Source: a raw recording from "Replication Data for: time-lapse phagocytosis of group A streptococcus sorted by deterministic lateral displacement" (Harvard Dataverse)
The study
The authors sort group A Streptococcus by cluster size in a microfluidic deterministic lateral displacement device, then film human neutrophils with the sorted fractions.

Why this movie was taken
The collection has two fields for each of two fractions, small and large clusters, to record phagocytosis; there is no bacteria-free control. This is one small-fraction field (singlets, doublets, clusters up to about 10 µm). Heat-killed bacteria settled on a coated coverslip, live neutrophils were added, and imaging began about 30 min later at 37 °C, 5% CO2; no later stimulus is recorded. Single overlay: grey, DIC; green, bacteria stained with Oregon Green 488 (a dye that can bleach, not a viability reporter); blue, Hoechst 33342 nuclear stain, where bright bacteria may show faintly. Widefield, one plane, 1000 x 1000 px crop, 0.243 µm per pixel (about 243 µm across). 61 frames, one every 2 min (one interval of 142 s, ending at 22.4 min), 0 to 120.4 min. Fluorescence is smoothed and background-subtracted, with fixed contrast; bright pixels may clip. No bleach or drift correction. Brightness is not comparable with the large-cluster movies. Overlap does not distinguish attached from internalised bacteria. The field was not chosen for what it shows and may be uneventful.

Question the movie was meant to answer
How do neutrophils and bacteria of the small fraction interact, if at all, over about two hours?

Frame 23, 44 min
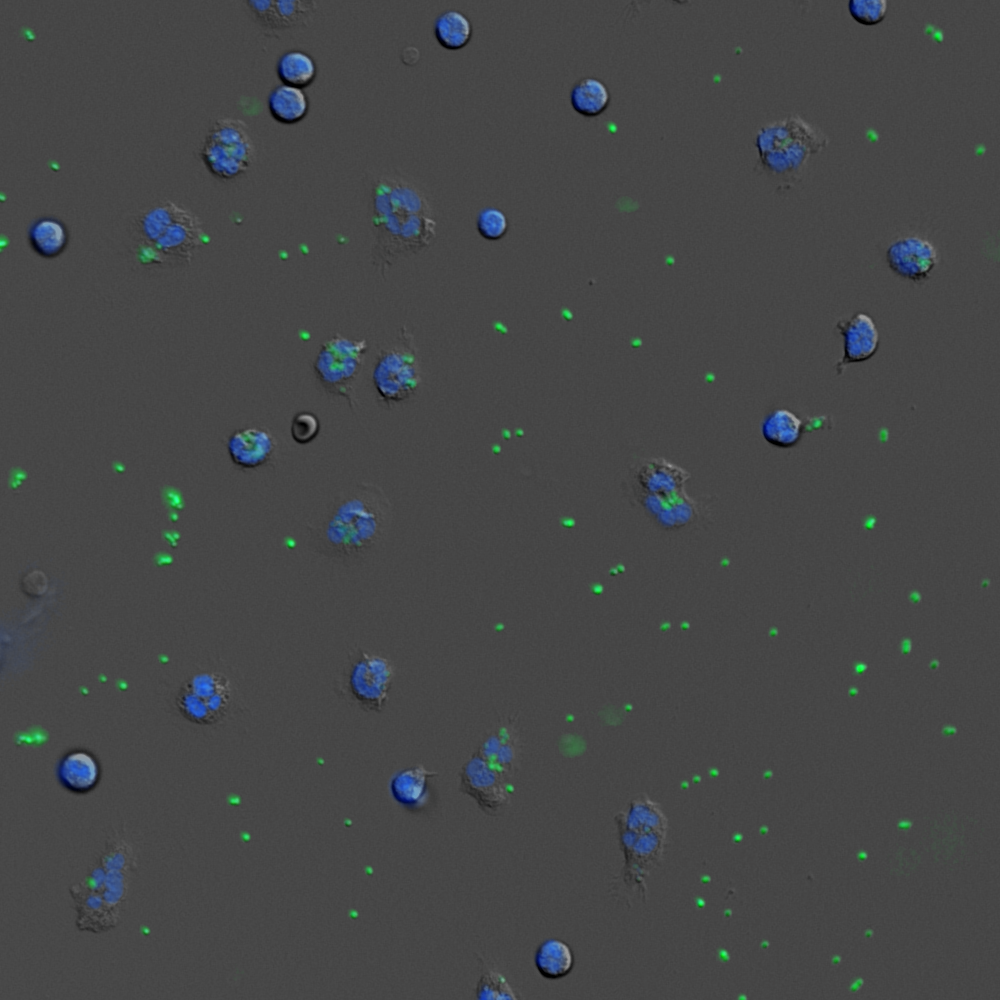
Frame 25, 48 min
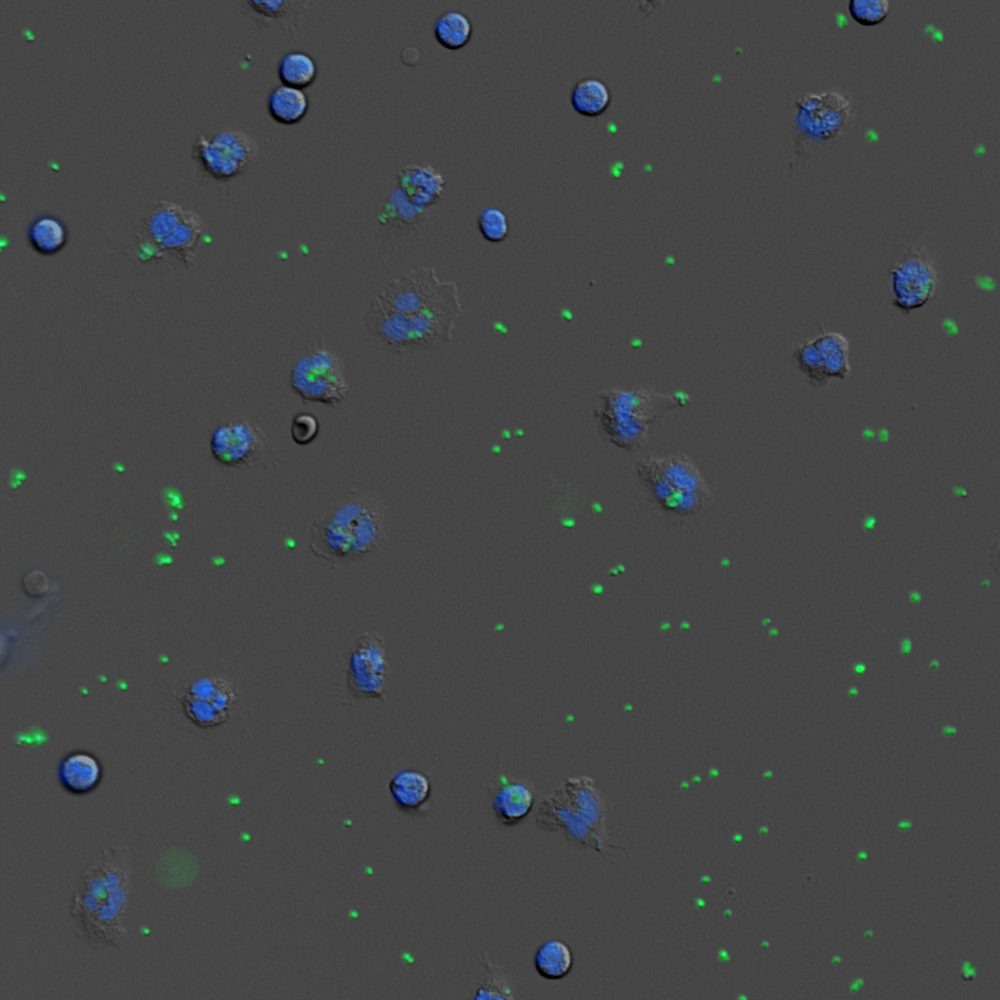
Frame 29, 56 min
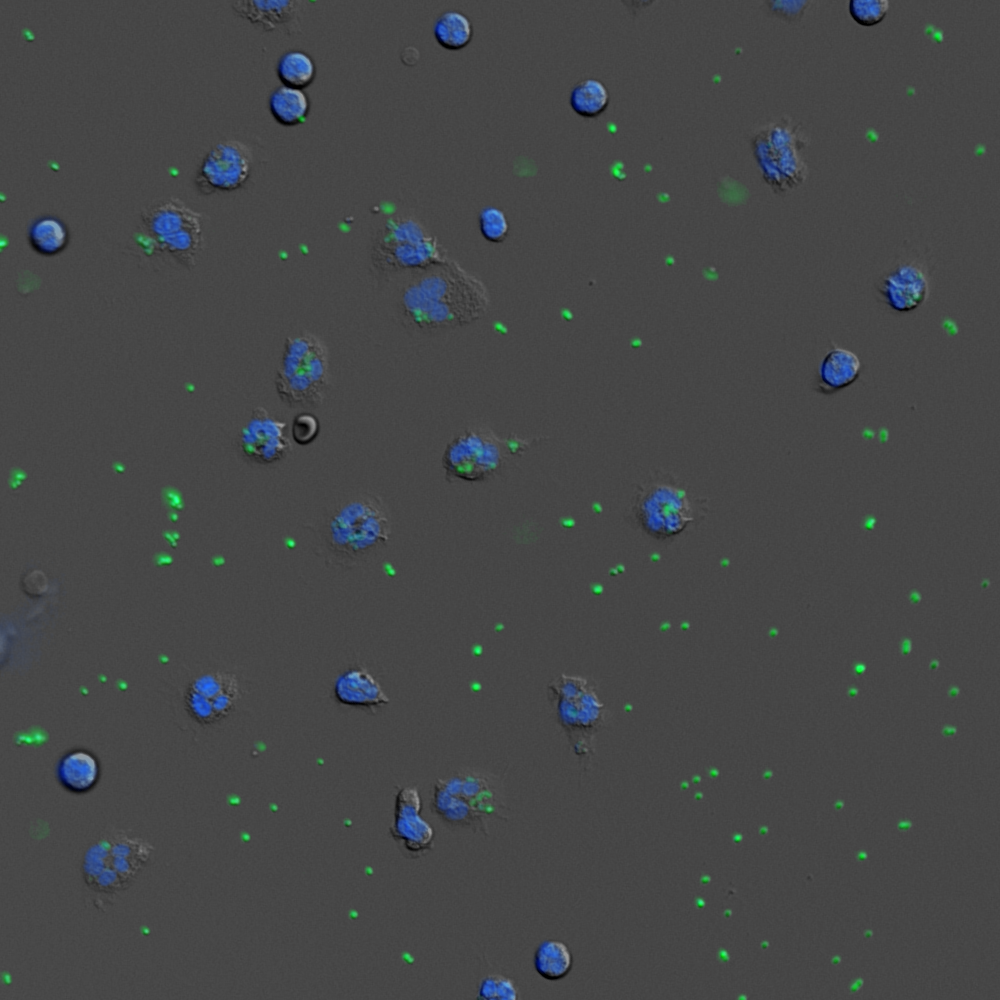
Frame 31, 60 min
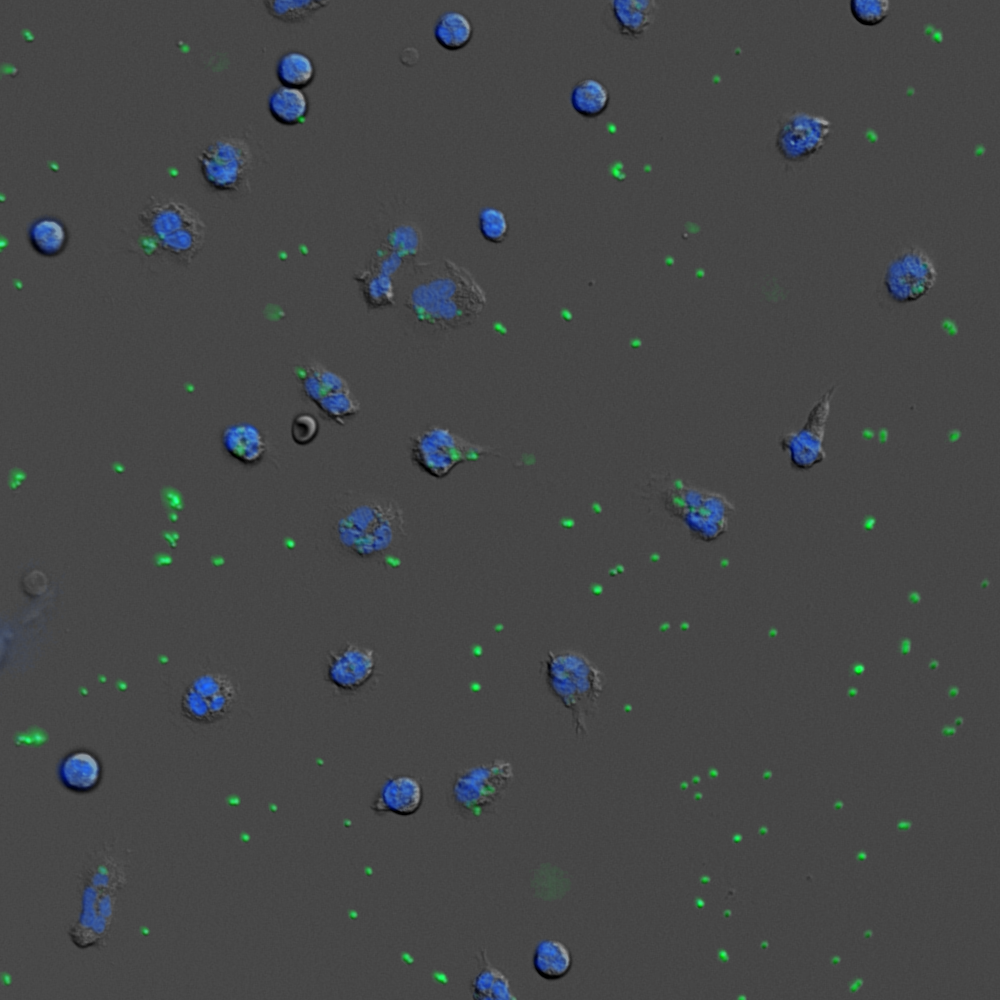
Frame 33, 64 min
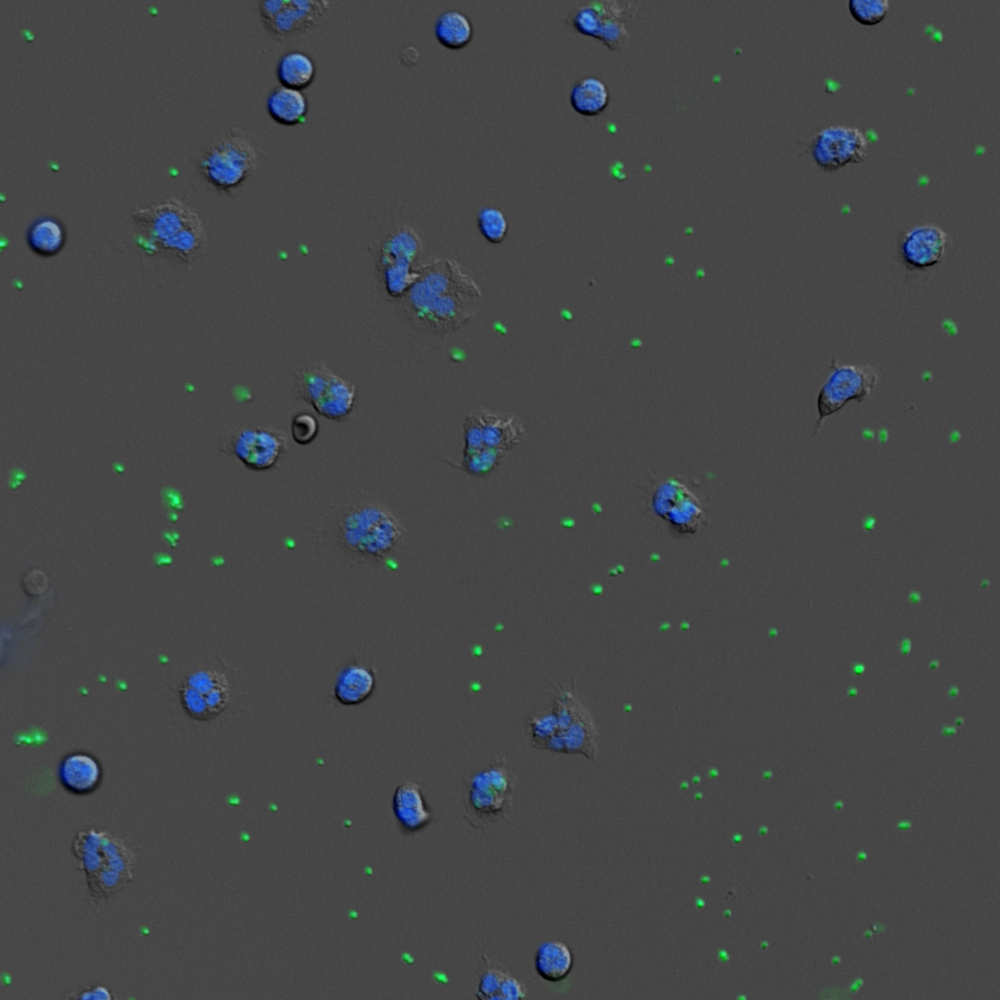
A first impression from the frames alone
Captured bacteria lose Oregon Green signal much faster than free bacteria in the same field. Seen in frames: cargo among the nuclear lobes is vivid around 22-48 min and weak by 90-120 min in most loaded cells, while free clumps stay bright. The earlier measurement in the summary gives a fall to about 40-45% in one loaded cell, against about 15% loss in stationary free bacteria. One captured bacterium became faint within 8 min. Established: Oregon Green loses brightness mainly in quite acidic conditions, and neutrophil phagosomes are reported to stay near neutral. Inference: oxidant destruction of the dye, enzymatic digestion with loss of the label, or late acidification could be at work. If so, the label doubles as a readout of sealed, active phagosomes, which simple overlap cannot provide. Clipping of free bacteria, defocus and cargo shedding remain rivals.

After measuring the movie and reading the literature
Swallowed bacteria lose their green dye fast
In all ten bacteria-laden neutrophils measured in this movie, the green dye on the captured, heat-killed streptococci faded more (to a median of 37%) than on uneaten bacteria in the same field (about 82%); this resembles the long-discussed loss of fluorescein-type dyes in neutrophil phagosomes, but the cause was not tested.

The cause comes first as a limit: no inhibitor, pH probe, inside/outside stain or z-stack exists for these movies, so why the dye fades cannot be settled here. That it fades can.

Neutrophils in this field gather heat-killed, Oregon Green-stained group A streptococci from the glass. Bacteria left behind are a built-in bleaching control: they keep 82% of their signal over about 90 minutes, and 83% in the sister field, clipped or not. In 10 of 10 usable loaded cells the cargo ended lower, at a median of 37% (range 12-66%, p=0.002), measured from a fixed window after the gulp. Four further tracks were discarded as mask errors. The reader's focal cell fell to about 40-45%, as stated, but had lost nothing by 20-28 minutes; the other nine stood at 30-73% by then. The single bacterium captured at 68-70 min fell below a tenth in about eight minutes, though its identity late on is inferred. In the second small-fraction movie 4 of 4 cells agree, two of them weakly. The large-cluster movies cannot test it.

Could the display have produced this? The movie is one plane, smoothed, background-subtracted, gamma-adjusted and overlaid. I undid the gamma and unmixed the colours. Blurring free bacteria digitally lowers their peak-to-integral ratio from 0.030 to about 0.02, whereas dimming leaves it unchanged; late off-lobe cargo reads 0.026-0.042, so it is dim but sharp. Off-lobe peaks fell in eight of nine cells and stayed level in one. Spots over the nuclear lobes showed no steady fall and were not relied on. Off-lobe cargo is already less than half as bright as free bacteria within six minutes, which may be fast loss or may be optics. Nearly empty cells drift up by up to a few units, which would hide loss rather than create it. In one flat cell, bacterium-like DIC bodies remain as the green drains.

The likeliest cause, at about even odds, is oxidation of the dye. MPO-dependent fluorescein chlorination is an old idea, but the paper that I opened on it also found that azide did not act through MPO. Phagocytosed bacteria are oxidised within seconds in a neutrophil-like line. Acid quenching fits poorly with reported early pH. Digestion with loss of fragments remains open, especially for slow cells.

The reader's step to a readout of sealed, active phagosomes is untested. The source paper was not available, and the record is silent. What is left as new is modest: this dye, on this bacterium, fading beside free controls. The practical caution is that green-based counts may miss older cargo.

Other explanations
1. Enzymatic digestion with release of labelled fragments (about 25% as main cause). For: slow cells such as the focal one; no diffuse green retained. Against: losses of half or more within about 20 min in several cells; DIC bodies persist in one cell.

2. Acidification (about 10%). For: Oregon Green dims in acid, and late pH was not measured. Against: reported phagosome pH is 7.78 at 2 min and 7.3 at 8 min (PMC7775508), or about 9 (PMC4401748).

3. Defocus or overlay masking as sole cause (about 5%). Cargo is not blurred late. Overlay masking is excluded only for off-lobe spots; over-lobe values were not relied on. The pass-over control was nearly empty: one spot in the other field did not dim under blue (0.60, 0.75, 0.85) and one main-field spot vanished for good, capture or detachment.

4. Shedding or hand-over (about 5% as main cause). Surface-attached bacteria come and go, but no matching deposits were seen around the cells inspected. Individual bacteria were not tracked through.

5. Phagosome-specific photobleaching (about 5%). Not excluded; ordinary bleaching explains about 18%.

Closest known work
Nearest opened: PMC4401748 (passages). It says fluorescein was thought by some to be bleached or quenched by MPO in neutrophil vacuoles, citing Hurst 1984 (MPO-dependent fluorescein chlorination) and Jiang 1997 (neither opened), and questions the azide evidence. Same: fluorescein-class dye, neutrophil phagosome. Differs: it is a pH study; it has no Oregon Green on GAS beside free bacteria.
PMC5839695 (passages): MPO-dependent oxidation of phagocytosed E. coli within seconds; cites Schwartz 2009 on neutrophil bleaching of GFP staphylococci (not opened). Differs: protein probes, cell line.
PMC2752193 (passages): Oregon Green-labelled S. pyogenes in HL-60 cells; uptake scoring, no fading in the passages read.
PMC7775508 (passages): phagosome pH 7.3-7.8 in the first 8 min.
PMC7873122 (passages): review of phagosomal HOCl.
PMC5684128: nothing relevant found.
Left as new: only the side-by-side fading of Oregon Green on captured and free GAS, and its spread between cells.

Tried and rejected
Tracks at (602,96), (352,67), (296,719) and (28,350) were rejected: neighbours or mask errors. Peak-normalised ratios were replaced by fixed-window ratios. The claim of a fast phase then a plateau is withdrawn as a finding: it fitted better in 9 of 10 cells, but with one more parameter, autocorrelated data, and end values in two cells (about 4 units) within the floor seen in nearly empty cells. Clipping as the source of the contrast was rejected.

